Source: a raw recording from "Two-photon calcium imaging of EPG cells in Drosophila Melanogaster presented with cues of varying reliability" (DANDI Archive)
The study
The authors ask how the reliability of visual and wind cues shapes the head-direction signal, and how cues are combined and learned. Head-fixed flies walk on an air-supported ball inside a 360-degree LED panorama. EPG neurons are head-direction cells; their axons tile the protocerebral bridge, a row of glomeruli in which each half maps the full circle of directions.

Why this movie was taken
It is one of many recordings, not chosen for what it shows. Adult female fly 12 (60D05/GCaMP7f) had a closed-loop stripe, moving with her own turns, whose contrast changed every 200 s. Clip: darkness until 19.8 s, then bright stripe to 59.46 s. Heading on the ball (cumulative): 0 at 0 s, about -215 degrees at 19.5 s, -482 at 36 s, -67 at 58.5 s, with smaller reversals. The bridge runs across the frame. Top: GCaMP7f fluorescence (brighter with calcium), mean of 12 planes. Bottom: rise above each pixel's 20th percentile in this clip; leftover brain movement also shows. 183 frames, about 0.33 s apart, each averaging 3 volumes; rigid in-plane motion correction, smoothed, rotated 90 degrees, possibly mirrored. Contrast fixed; no bleaching correction stated; scale not recorded.

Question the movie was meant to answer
How is EPG activity distributed along the bridge over time, and does it change with the fly's turning or when the stripe appears?

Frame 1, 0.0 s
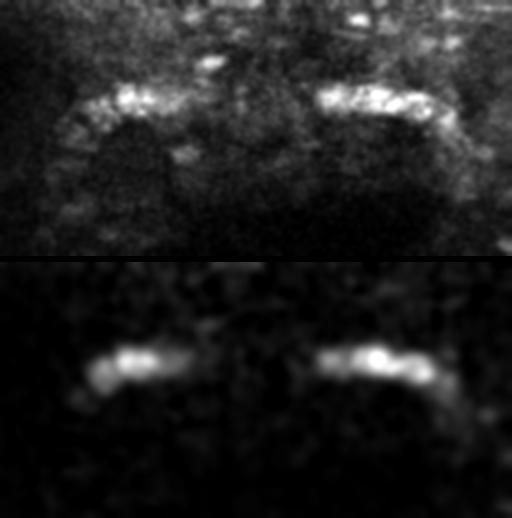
EPG neurons hold the fly's sense of heading as a localized patch of activity, and here that patch appears twice, once in each half of the protocerebral bridge. From other work, each EPG neuron has its dendrites in one wedge of the ring-shaped ellipsoid body and sends its axon to one bridge glomerulus, so a single bump on the ring becomes a pair in the bridge. Recurrent excitation and broad inhibition, partly from Delta7 neurons, keep the bump compact; PEN neurons shift it when the fly turns, and inhibitory ring neurons tie it to visual landmarks.

The fly is in darkness now, so any heading update must come mainly from self-motion. GCaMP7f reports high calcium over several neighbouring glomeruli in each half, while the glomeruli near the midline and along the outer arms stay dim. The bump is wider and stronger in one half, which could reflect uneven expression or depth as much as activity. Bright spots outside the bridge barely register in the rise-above-baseline signal, so they are probably steady fluorescence, perhaps cell bodies.

The test is whether both bumps travel together as she turns, and whether the stripe, arriving at 19.8 s, moves, sharpens or strengthens them.

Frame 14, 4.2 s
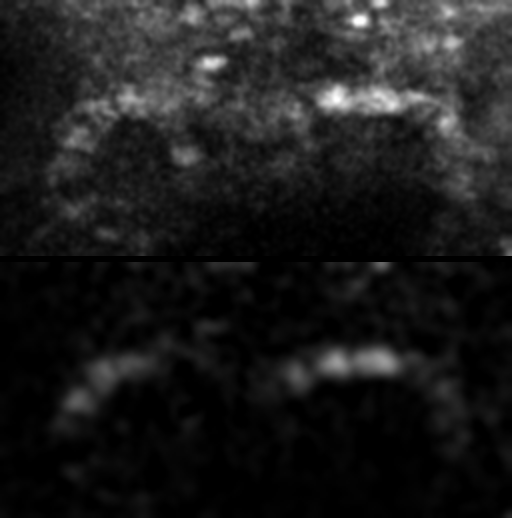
The EPG population keeps one heading estimate in the dark, but that estimate wobbles and weakens. By 4.2 s both bumps have moved the same way along the bridge, by roughly one to one and a half glomeruli: one half's activity spreads outward down its arm, while the other half's retreats from its arm and recruits a glomerulus nearer the midline. Such matched movement is expected if both halves read out a single bump on the ellipsoid body ring.

The path is not steady. The bump shifts by more than a glomerulus and dims by 1.3 s, swings back to its starting glomeruli by 2.3 s, broader but not fully recovered, then fades and shifts once more. Her recorded heading changes by only 12 degrees by 1.5 s and 46 degrees by 4.5 s, so net turning does not account for swings of this size. Brief turns between heading samples are possible, but drift of a weakly held estimate, with no landmark to correct it, is more likely. Spots outside the bridge stay bright, so bleaching or focus loss is an unlikely cause of the fading. In other recordings bump amplitude rises with turning speed (PMC5440168), so slow turning could also explain the weakness.

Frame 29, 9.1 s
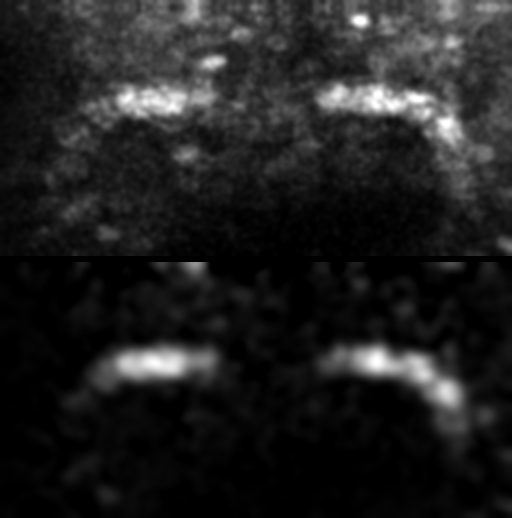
The EPG network goes from a weak, diffuse heading estimate to a strong, compact one, and the estimate moves as it strengthens. The bump first swings back at 5.2 s, then fades, and by 6.5 s calcium is spread thinly along the bridge, even through the midline glomeruli. By 8.5 s it has re-formed near its 4.2 s position. Within the next 0.6 s, activity in one half leaves the outer arm for glomeruli nearer the midline, while the other half's activity spreads outward into its arm, a shift of about two glomeruli, or 87 degrees.

Because some glomeruli dim as others brighten, this is a moving bump, not just a rise in gain. Her heading changes by 87 degrees between 7.5 and 9.0 s, so a real turn, carried by stronger PEN drive from one side, is the likeliest cause. In contrast, she turned only 25 degrees between 4.5 and 7.5 s, while the weak bump wandered by more than that. The midline falling quiet fits stronger recurrent excitation and inhibition. The recovery, with no stripe present, argues against the lack of a landmark alone explaining the earlier weakness; faster turning may have raised the gain.

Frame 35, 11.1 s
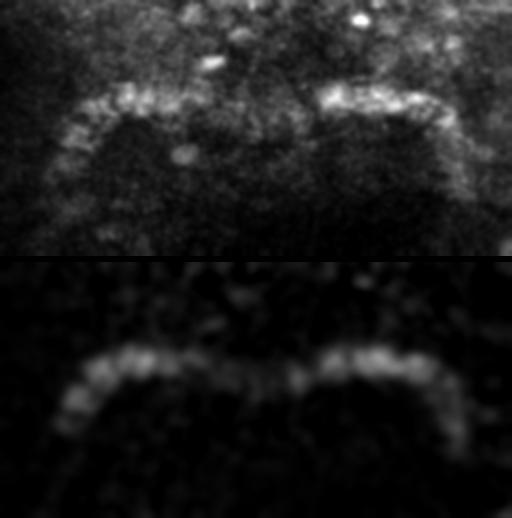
The EPG network walks its heading estimate back the way it came, then loses its compactness. Until about 9.5 s the bump holds or edges slightly further. From 9.8 to 10.8 s, calcium in one half creeps outward into the arm as the glomeruli nearer the midline dim, while the other half drains from its outer arm and keeps its strongest activity closer to the midline. The matched shift is a little over one glomerulus, slower than the jump before 9.1 s. Her heading swings back by 69 degrees between 9.0 and 10.5 s, close to the bump's 59-degree retreat, so the two opposite movements follow a turn and its counter-turn, integrated without a landmark.

By 11.1 s, one frame later, both peaks drop sharply, and weak calcium appears in the midline glomeruli and again in the outer arm just vacated. This resembles the diffuse state at 6.5 s: recurrent excitation and inhibition probably no longer concentrate activity as strongly. Heading changes by only 6 degrees between 10.5 and 12.0 s, so weaker drive as she stopped turning is more likely than smearing of a fast sweep. Spots outside the bridge remain bright, arguing against general signal loss.

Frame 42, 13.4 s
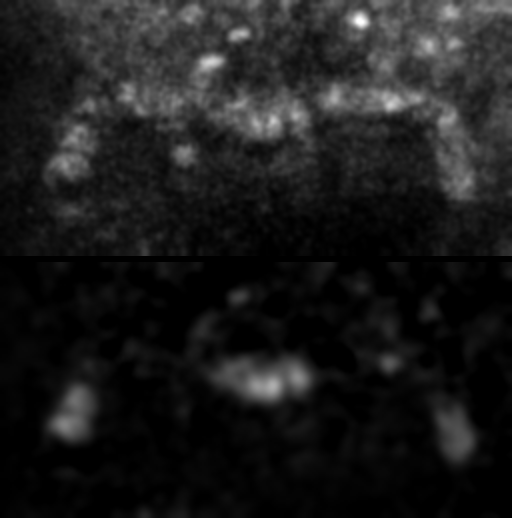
The EPG network moves its heading estimate about 100 degrees round the ring while the fly barely turns. Activity fades in the middle of both bridge halves while the midline glomeruli and both outer arms gain calcium, and by 13.4 s these three patches stand almost alone. They are still one bump: each half maps a full circle, so its innermost and outermost glomeruli represent neighbouring directions, and a bump at that seam lights both ends.

The change looks more like a handover than a steady sweep. From 11.4 to 12.7 s old and new sites are weakly active together; the new site dominates by 13.1 s and strengthens sharply by 13.4 s. Her heading goes only from -89 degrees at 10.5 s to -83 at 12.0 s and -107 at 13.5 s, so turning does not explain the relocation. Probably a weakened bump, with no landmark to hold it, let a rival site grow until recurrent excitation and inhibition selected it, although GCaMP decay and averaging could hide intermediate steps. Drift of the compass relative to true orientation in darkness is known from other work (PMC12724720).

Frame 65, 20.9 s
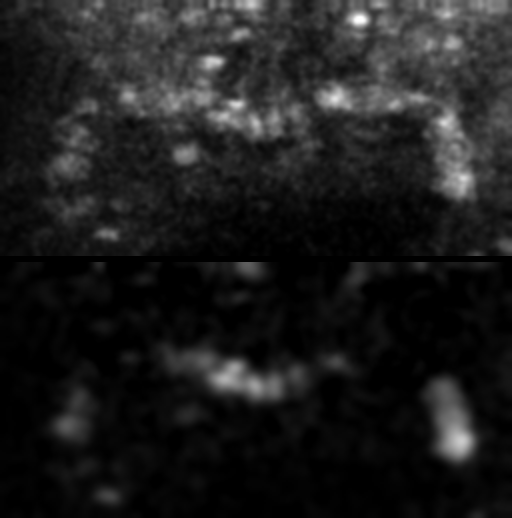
The EPG bump hovers around the seam of the heading map in darkness, only loosely tied to her turning, then moves the other way soon after the stripe appears. It fades by 14.7 s, then by 16.0 s returns stronger and shifted about one glomerulus: midline activity spreads into one half's inner glomeruli and that half's outer arm falls silent, while the opposite arm's activity climbs inward. By 17.0 s it is back at the seam. She turns 76 degrees between 16.5 and 18.0 s, yet the bump shows little net movement. Then, while her heading is nearly constant until 19.5 s, calcium sinks to its lowest level so far.

Still forward at 19.9 s, the bump starts to reverse by 20.3 s. By 20.9 s the silent outer arm is strongest, its partner has dimmed, and central activity has moved into the other half's inner glomeruli, about two glomeruli from 19.6 s. Her heading changes by 41 degrees between 19.5 and 21.0 s, in the direction that should move the bump this way. That covers about half of the shift; visual ring-neuron inhibition pulling the bump toward a stripe-matched position probably adds the rest. The strength is not clearly visual, since the bump was comparably strong in darkness.

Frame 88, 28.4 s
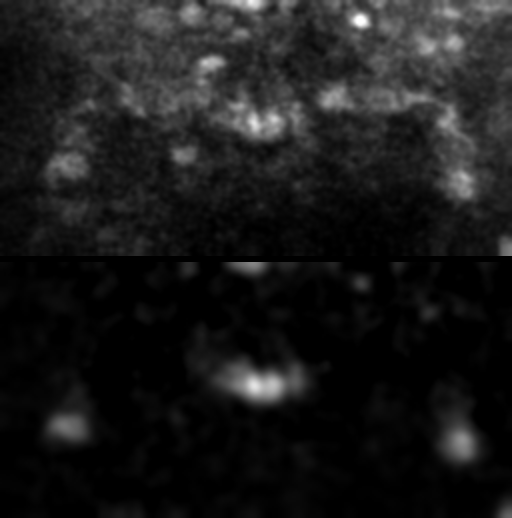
With the stripe on, the EPG bump first fails to follow a large turn, then moves with the fly. By 21.2 s it has spread further from the seam, and by 22.9 s it has slid back about one and a half glomeruli, relighting the outer arm that had dimmed. Her heading runs from -174 to -343 degrees between 21.0 and 22.5 s: right direction, but about three times as far as the bump. The offset between bump and heading therefore changes by roughly 110 degrees, which fits ring neurons re-anchoring a drifted estimate to the stripe. In other work most flies return to their stored offset when a cue reappears after darkness (PMC12724720).

After that she turns back 93 degrees by 25.5 s, and the bump matches her. By 24.8 s the weaker outer arm has gone silent, and by 25.8 s central activity has moved outward into that half while the opposite arm's activity climbs inward, nearly 90 degrees in all. Both halves then reverse, and by 28.4 s calcium sits at the midline and both arm tips. She has turned 146 degrees by 28.5 s and the bump about 80, so it still has ground to make up. PEN drive and the moving stripe can now act in agreement.

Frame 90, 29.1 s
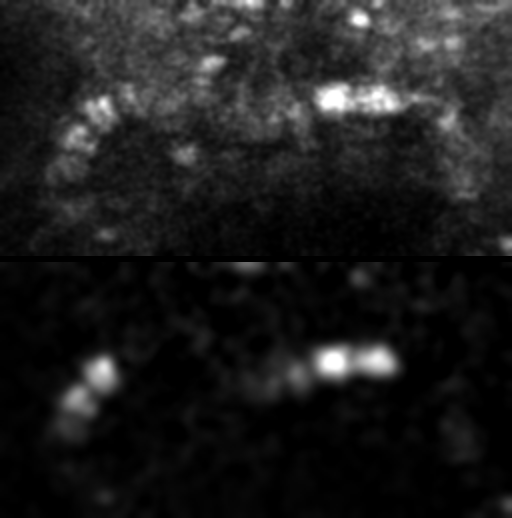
The EPG bump leaves the seam in a fast, continuous sweep of roughly two glomeruli in 0.7 s, measured at about 83 degrees. At 28.7 s, activity has moved from the midline into one half's inner glomeruli and its outer arm is dimming, while the opposite arm's activity climbs inward from its tip. By 29.1 s each half holds a compact patch of about two glomeruli, with weak calcium trailing where the bump came from, perhaps partly slow GCaMP decay.

Intermediate glomeruli light up on the way, and one outshines both its neighbours at 28.7 s, so this is a travelling bump rather than the handover suspected near 13 s. Her heading turned 146 degrees between 25.5 and 28.5 s, and with this sweep the bump has now moved about 160 degrees since 25.8 s, in the matching direction. A brisk turn late in that interval, with PEN neurons pushing and the closed-loop stripe moving in agreement, is the likely driver. The bump can trail the turn slightly: other recordings report a lag of about 0.2 s (PMC12724720). The brighter signal mostly reflects which glomeruli the bump has entered, not a clear rise in gain.

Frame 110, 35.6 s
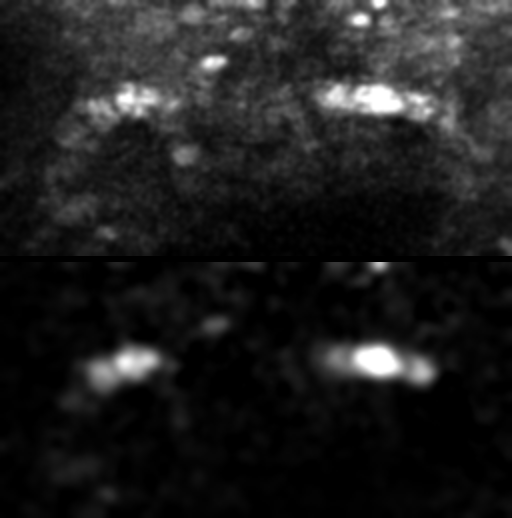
The EPG network carries its heading bump back and forth with the fly and ends about one glomerulus further along the map. The bump holds until about 29.7 s, then slips back by one glomerulus by 32.3 s, as activity moves toward the midline in one half and down the arm in the other. It recovers forward by 33.7 s, slips again by 34.6 s, and by 35.6 s is intense, having moved outward in the first half and inward in the second.

Each change of direction has a partner in her heading, which goes back 25 degrees by 31.5 s, on by 34, back by 13, then on by 88 between 34.5 and 36.0 s. Small turns, carried by PEN neurons and the moving stripe, are therefore the likely cause. The bump looks dim at 32.3 s mainly because the glomeruli it occupies there give weaker signals, as at 17.0 s; relative to each glomerulus's own range it weakens little, and it stays as compact as at 29.1 s. This is a small displacement of a stable bump, unlike the diffuse state at 6.5 s in darkness. The bump is now roughly three glomeruli, or 135 degrees, from the seam, in line with her turning since she began to be followed near 24 s.

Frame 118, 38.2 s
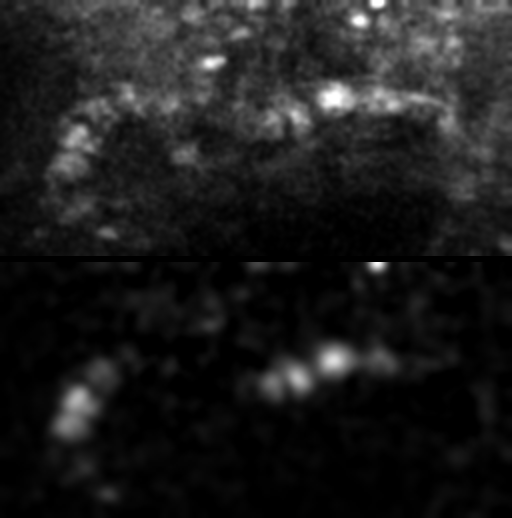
The EPG bump reaches the far point of its excursion and then sweeps back toward the map's seam. Between 35.6 and 36.6 s it edges forward by less than a glomerulus while staying intense and compact. By 36.9 s it has turned around, and by 38.2 s one half's activity has moved toward the midline while the other half's has slid outward down its arm, about two glomeruli (98 degrees) in 1.6 s. Intermediate glomeruli take over in order, so the bump travels rather than jumps.

The reversal comes within about a second of the heading sample at 36 s (-482 degrees), after which she turns back to -387 by 37.5 s and -322 by 39.0 s. That timing and size favour a real counter-turn, with PEN drive switching sides and the closed-loop stripe moving in agreement. Calcium is still high when the backward motion starts, so a weak bump is not needed for reversal. The lower peak at 38.2 s reflects entry into glomeruli near the seam that give weaker signals, and the slight spread in one half may partly be smearing from rapid motion and GCaMP decay.

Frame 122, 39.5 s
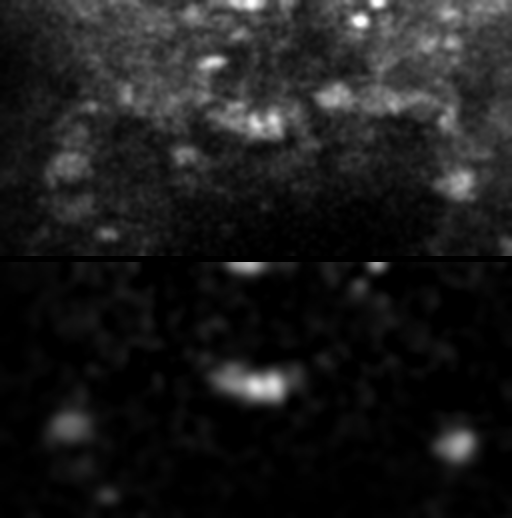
The EPG bump keeps travelling in the direction it took after its reversal and arrives at the seam of the heading map. The trailing glomeruli empty first: by 38.6 s the brightest one at 38.2 s has dimmed sharply, and activity closes in on the midline. The opposite arm's activity settles toward its outer end and fades. Between 38.9 and 39.2 s the other outer arm, almost silent until then, lights in place without its neighbours being recruited. This is what wrapping predicts: as one half's bump runs off its inner end, it reappears at its outer end.

By 39.5 s the newly lit arm outshines its partner and central activity extends past the midline, so the bump is probably just starting to cross. The move is about one to one and a half glomeruli, slowing in the last 0.3 s. The rapid clearing supports smearing at 38.2 s. Continued counter-turning would explain the direction; if so, the bump should go on beyond the seam.

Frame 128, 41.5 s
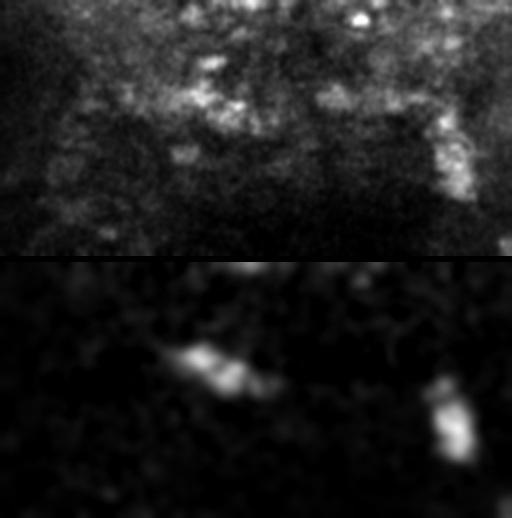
The EPG bump crosses the seam of the heading map and keeps going, as a continuing counter-turn would predict. After a brief dip in calcium at 39.9 s, the half whose bump had been sliding outward loses its arm tip by 40.5 s. Its activity continues in its inner glomeruli and moves outward as the midline dims. In the other half, the newly lit outer arm strengthens from 40.2 s, then recruits the next glomerulus inward, with a third faintly active by 41.5 s.

Both halves move in the same direction as before the seam, by roughly one to one and a half glomeruli in 2 s, more slowly than the sweep before 38.2 s. PEN drive from one side and the moving stripe probably carry the bump together. Since the reversal it has covered about five glomeruli, or 224 degrees. Her heading has come back 196 degrees by 40.5 s and is almost unchanged at 42.0 s, so bump and heading agree to within about half a glomerulus across the seam, and the slowing fits her slower turn.

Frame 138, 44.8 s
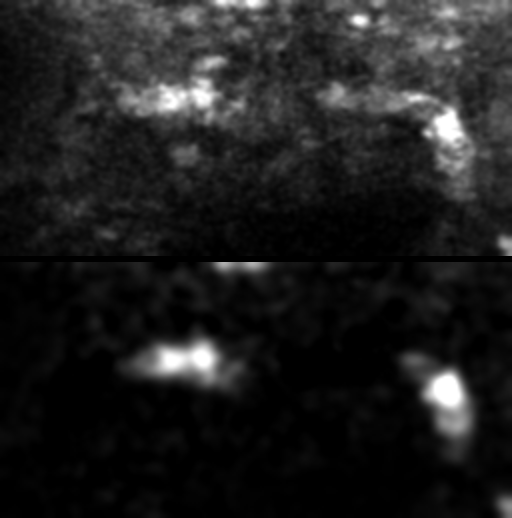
The EPG network falters briefly, then carries its heading bump further past the seam of the map. By 42.1 s calcium dims and the bump slips back by about half a glomerulus: midline activity returns in one half, and the opposite arm's activity retreats to its tip. Both recover by 42.5 s. From 43.1 s the midline empties as activity moves outward in the first half, while the second half's peak climbs inward, very bright by 43.8 s. It pauses there, and by 44.8 s each half recruits the next glomerulus along.

The net advance is about one glomerulus, making roughly six since the reversal. Her heading is level from 40.5 to 42.0 s, then moves on by 56 degrees by 43.5 s and 17 more by 45.0 s, so the pause and the renewed advance follow her turning. The small slip may be a brief counter-turn or a settling of the bump onto the stripe after it ran slightly ahead. Its calcium is lower, but much of the later brightness comes with entry into glomeruli that signal more strongly, so it does not show that turning raised the gain.

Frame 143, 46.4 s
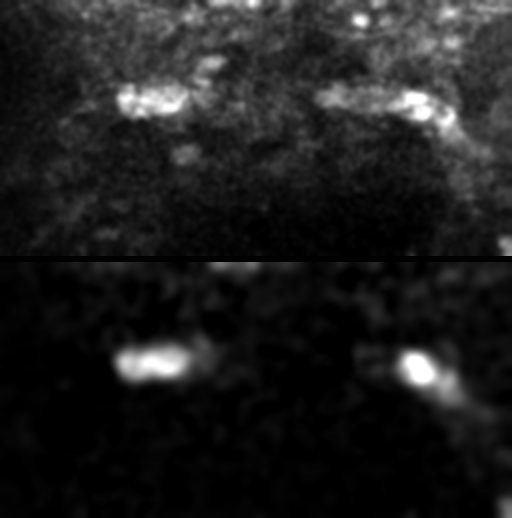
The EPG bump holds, slips back slightly, then steps forward quickly by about one glomerulus. Until 45.4 s one half's activity leans toward the midline and the other half's leans down its arm, though the peak glomerulus there stays put. The lean reverses by 45.7 s. At 46.1 s that peak and its inner neighbour are both strongly active, and by 46.4 s the neighbour dominates and the lower arm has nearly emptied. In the first half, activity moves outward and the inner glomerulus dims.

This is local handover between adjacent glomeruli: EPG axons fill separate glomeruli, so small rotations change the balance between neighbours before the peak shifts. A renewed burst of counter-turning is the likely cause, adding to roughly seven glomeruli (about 315 degrees) since the reversal, within the 415 degrees she covers by 58.5 s. Calcium drops only modestly during the slip, mainly in one half, so backward movement does not require a clearly weakened bump.

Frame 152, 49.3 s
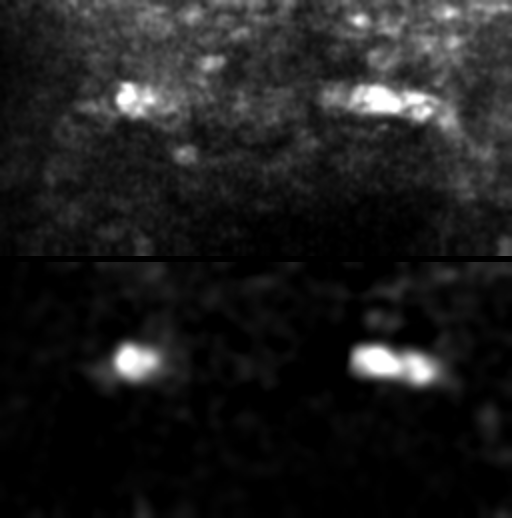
The EPG network carries its heading bump about one more glomerulus in the same direction, by gradual handover between neighbours. In one half the inner of two active glomeruli fades while the outer one brightens, with faint calcium beginning beyond it by 49.3 s. In the other half the lower arm empties and the next glomerulus inward fills until it outshines the former peak, which stays active.

The bump nearly pauses between 47.4 and 47.7 s, its backward movement of a few degrees being too small to call a heading wobble. Most of the shift follows over 1.6 s, slower than the step before 46.4 s. Her heading moves 20 degrees between 46.5 and 48.0 s and 30 between 48.0 and 49.5 s, so a gentler counter-turn that unbalances PEN drive fits both the pace and the direction. Recurrent excitation and inhibition keep the bump compact, with the midline silent.

The total since the reversal is now roughly eight glomeruli, or 350 degrees, nearly a full circle, against about 360 degrees of heading by 49.5 s. The agreement holds to within a fraction of a glomerulus.

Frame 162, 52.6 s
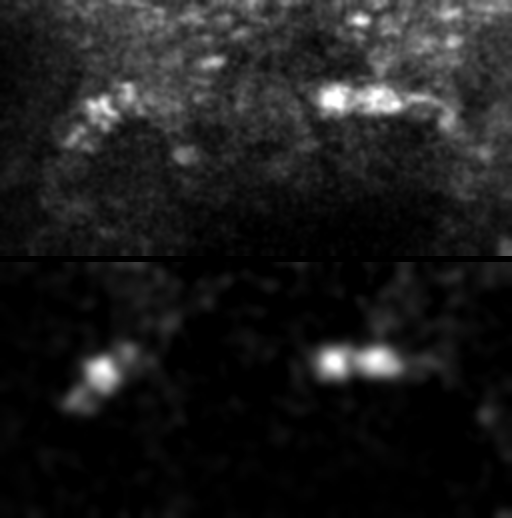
The EPG network rocks its heading bump forward and back before committing to about one more glomerulus in the counter-turn direction. By 50.3 s one half has recruited the next glomerulus outward, while the other half's trailing glomerulus has nearly emptied and the next one inward has begun to light. Both halves then retreat, regaining the 49.3 s pattern by 51.6 s. They start forward again by 51.9 s, and by 52.6 s the newly recruited glomeruli are strongly active.

The rocking, nearly 30 degrees and matched in both halves while spots outside the bridge stay put, points to a real wobble of the estimate. Her heading shows no net change between 49.5 and 51.0 s, as the bump's return would predict, and then moves 53 degrees by 52.5 s, matching the final step. Small turns that shift the balance of PEN drive are the likely cause. The final step is not accompanied by higher peak calcium; calcium shared between neighbours may contribute.

Roughly nine glomeruli, or 405 degrees, have now passed since the reversal, against 414 degrees of heading by 52.5 s. Bump and heading are tracking nearly one-to-one.

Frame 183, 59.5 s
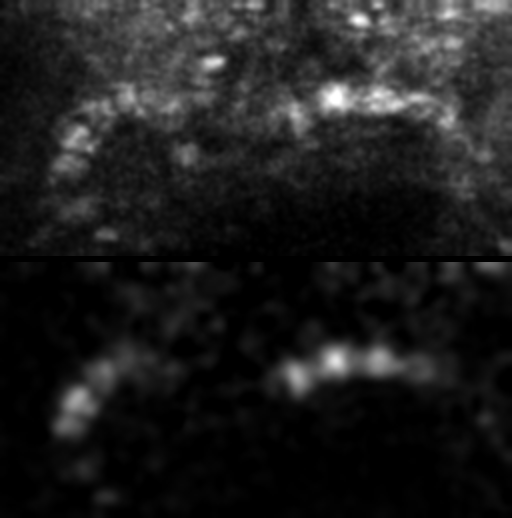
The EPG bump stops making steady headway and swings back and forth with the fly. Both halves first retreat by about half a glomerulus at 53.6 s, regain and slightly pass the 52.6 s pattern by 54.9-55.9 s, then retreat by more than a glomerulus, so that by 57.2 s they are back near their 49.3 s position, with strong calcium packed into about two glomeruli per half. From 58.2 s the bump runs forward again in the counter-turn direction.

Her heading makes the same moves: back 26 degrees by 54.0 s, forward 21 by 55.5 s, back 47 by 57.0 s, forward 53 by 58.5 s. By 58.8 s the bump stands where it was at 52.6 s, about 407 degrees from the reversal, against her 415-degree return by 58.5 s. PEN drive switching sides with each turn, together with the closed-loop stripe, explains this well.

By 59.5 s activity has moved forward a further 30 degrees, spread over three to four glomeruli per half. Its peak is lower, but the glomeruli it has entered give weaker signals, so the network need not have weakened. The spread probably includes smearing of a fast sweep by averaging and GCaMP decay; no heading is recorded after 58.5 s.

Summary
EPG neurons hold the fly's heading as one bump of activity on the ellipsoid body ring, which appears as a matched patch in each half of the protocerebral bridge. From other work, recurrent excitation and broad inhibition keep it compact, PEN neurons push it during turns, and ring neurons anchor it to landmarks.

In darkness the bump wandered, became diffuse near 6.5 s, followed one turn and counter-turn (8.5-10.8 s), then between 11.1 and 13.4 s relocated by about 100 degrees to the seam of the map while her heading barely changed. The stripe came on at 19.8 s. From 20.3 s the bump shifted about two glomeruli, then followed only a third of a 169-degree turn (21.0-22.5 s). After that it moved with her: away from the seam (28.7-29.1 s), to a far point at 36.6 s, back across the seam by 41.5 s and on by about nine glomeruli by 52.6 s. It then swung back and forth with her last small turns and was advancing again at 59.5 s.

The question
Largely answered for this clip. EPG activity forms two coordinated patches, or three at the seam (13.4 s), and they move together. Tracking depends on when one looks. In darkness the bump answered the turn near 9 s, but its offset from heading wandered through most of a circle. From 22.5 s to the end, bump position matched heading almost one-to-one (slope 0.99, offset varying by about 11 degrees, bump lagging about 0.3 s), before as well as after the reversal at 36 s. The change falls within about 3 s of stripe onset. It is one switch in one fly, and heading is sampled only every 1.5 s. In other flies of this dataset the bump tracked fairly well during 20 s of darkness (fly 9) or moved at about half the fly's rotation in darkness after a bright stripe (fly 11), so the poor tracking here is not universal. The bump was also more compact later, but it had begun to sharpen by 13-17 s, in darkness, so the stripe cannot take all the credit.

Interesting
1. The network seems to re-anchor to the stripe within about 3 s: the offset between bump and heading shifts by roughly 180 degrees between 19.5 and 22.5 s, then stays put. Other work finds that most flies recover a stored offset when a cue returns after darkness (PMC12724720). Fairly confident of the timing, less of the cause; compare the offset with that in this fly's earlier bright blocks and across repeated onsets.

2. Relocation seems to have two modes: old and new sites were weakly active together at 11.4-12.7 s with almost no turn, whereas intermediate glomeruli lit in order at 28.7-29.1 s around a large turn. A weakened network without a landmark may let a rival bump win. Moderate confidence; use faster imaging with full heading, and perturb Delta7 neurons.

3. Bump brightness is a poor guide to gain here. Glomeruli near the seam signal about half as strongly as others, so a displaced bump looks dim (32.3, 59.5 s) without loosening, and under the stripe turning speed did not predict amplitude corrected for this. Other recordings do find amplitude rising with turning (PMC5440168). Confident about the brightness bias; test gain with per-glomerulus normalization, walking speed and PEN silencing.

